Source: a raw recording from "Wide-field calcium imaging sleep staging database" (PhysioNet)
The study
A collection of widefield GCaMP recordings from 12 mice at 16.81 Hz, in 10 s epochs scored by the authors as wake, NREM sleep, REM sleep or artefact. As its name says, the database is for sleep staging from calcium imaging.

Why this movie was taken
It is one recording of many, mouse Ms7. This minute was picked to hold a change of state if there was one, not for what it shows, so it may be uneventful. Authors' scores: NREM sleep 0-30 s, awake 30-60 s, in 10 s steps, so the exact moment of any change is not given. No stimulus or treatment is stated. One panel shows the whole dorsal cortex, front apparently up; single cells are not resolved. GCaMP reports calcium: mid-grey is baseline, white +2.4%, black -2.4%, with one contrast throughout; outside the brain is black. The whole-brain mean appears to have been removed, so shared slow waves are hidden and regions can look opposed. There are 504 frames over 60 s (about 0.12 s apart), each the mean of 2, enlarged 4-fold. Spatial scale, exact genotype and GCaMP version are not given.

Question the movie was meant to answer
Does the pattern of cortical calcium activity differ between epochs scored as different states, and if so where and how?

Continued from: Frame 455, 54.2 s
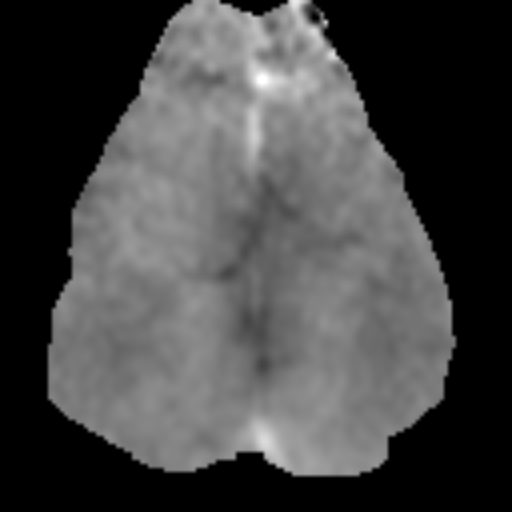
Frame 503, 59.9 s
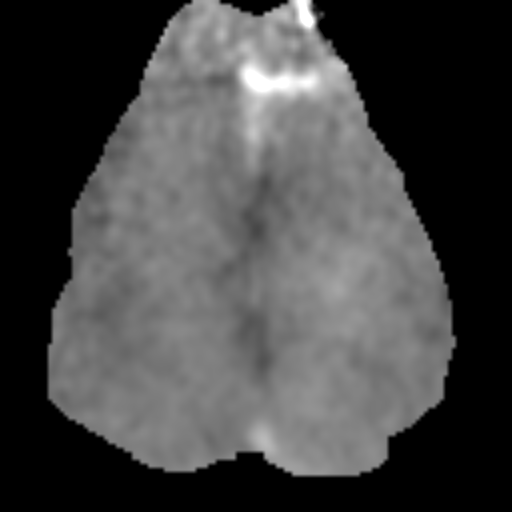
Posterior neurons become relatively more active once a broad low phase passes, then cortex levels out. At 54.6 s lateral posterior cortex is low on both sides, near -0.5%, and at 55.1 s the dip also occupies medial sensorimotor cortex, most clearly along a draining vein in one hemisphere, which favours a blood contribution. That side clears by 55.6 s, but lateral posterior and somatosensory cortex opposite stays low until about 57.5 s. Medial visual-parietal cortex rises on both sides from 56.1 s, strongest at 57.0 s. This is a weaker, less symmetrical version of the 43.7 s opposition, compatible with shared thalamic or callosal drive, and it fades by 58.0-58.9 s.

The confluence and anterior sinus flare at 54.6-55.1 s, subside by 56.1 s, and flare again at 59.9 s. This last flare comes with faint tributaries and only a weak, patchy cortical dip, so front-vein swings do not reliably bring a broad dip; local movement or displaced blood fits better.

Visual-parietal versus somatosensory opposition thus appears in both scored states. The middle sinus is still dark, but the tributaries have largely faded while the score remains wake, so their darkness is not a steady marker of wakefulness here.

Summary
Neurons across the mouse's dorsal cortex work as connected regional networks, and GCaMP reports their pooled calcium relative to the whole-brain mean. In scored NREM, somatosensory-parietal cortex dipped on both sides while visual areas rose (12.2, 21.1 s), with a partial reversal at 16.6-17.3 s in which one hemisphere led by about half a second. From about 24 s, one hemisphere's parietal-posterior somatosensory cortex rose alone, and a smaller mirror-image focus grew from 29.3 s. At 30.5 s, close to the scored awakening, the venous system was jolted: the sagittal sinus flipped between dark and bright twice by 31.7 s, probably from movement or displaced blood, and then stayed dark to the end. In scored wake, posterior cortex rose at 34.1 s and fell at 37.7 and 42.0 s. Visual-parietal and somatosensory cortex opposed each other at 43.7 s, the low phase spread forward into frontal cortex by 44.7 s, and a weaker opposition returned at 57.0 s. By 59.9 s cortex was nearly even. The anterior veins flared and plunged in both states, so part of the broad cortical signal may be vascular or mechanical.

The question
Not convincingly for cortical neurons. The parietal patch gained a counterpart around the switch, and one-sided events such as the lateral posterior rise at 39.7 s were prominent in wake. However, the main regional pattern, visual-parietal cortex high against somatosensory cortex low, occurred in both NREM and wake with similar maps (correlations 0.82 between 12.2 and 21.1 s, about 0.7 between those and 43.7 s). Coupling between matching sites of the two hemispheres averaged 0.67 in NREM and 0.55 in wake, with single stretches overlapping, and activity at 0.5-4 Hz did not fall consistently in wake. Mean subtraction hides the shared slow waves most expected to distinguish NREM. The clearest lasting change was vascular: the middle sinus stepped from about -0.3% to -0.9% around 31 s. In three other recordings of this mouse the same sinus fell, rose or barely changed around scored wake, so it is not a general marker. The first and last frames resemble each other mainly in the front veins; their cortical patterns match only weakly (0.31).

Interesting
1. Parietal-posterior somatosensory cortex became raised on one side from about 24 s, before scored wake, and its mirror site followed from 29.3 s, before the venous jolt. It could be local arousal, one-sided sensory input or a local NREM event. Moderately sure the early rise is neuronal, less so for the lasting compact patch, whose slow changes track the neighbouring veins; the link to waking is a guess. Test: align many awakenings to EEG, EMG and whisker video, with haemoglobin-corrected calcium.

2. The somatosensory low phase lasted about 3.2 s on one side (43.0-46.2 s) and reached frontal cortex about 0.6 s after somatosensory cortex in both hemispheres. A slow sensorimotor drive could coordinate these networks; a single sleep-like silence fits poorly. Fairly sure of the pattern, less of its cause. Test: record local field potentials and spikes in both areas, and silence thalamic or callosal input.

3. Tributary veins began to darken at about 20 s, some ten seconds before scored wake, were darkest near 37 s and had largely faded by 58 s, while the middle sinus changed in one step and the anterior veins varied separately. Venous filling may begin to change before awakening, or be unrelated to it. Moderately sure it is vascular. Test: image haemoglobin absorption and a calcium-insensitive fluorophore while tracking brain motion.

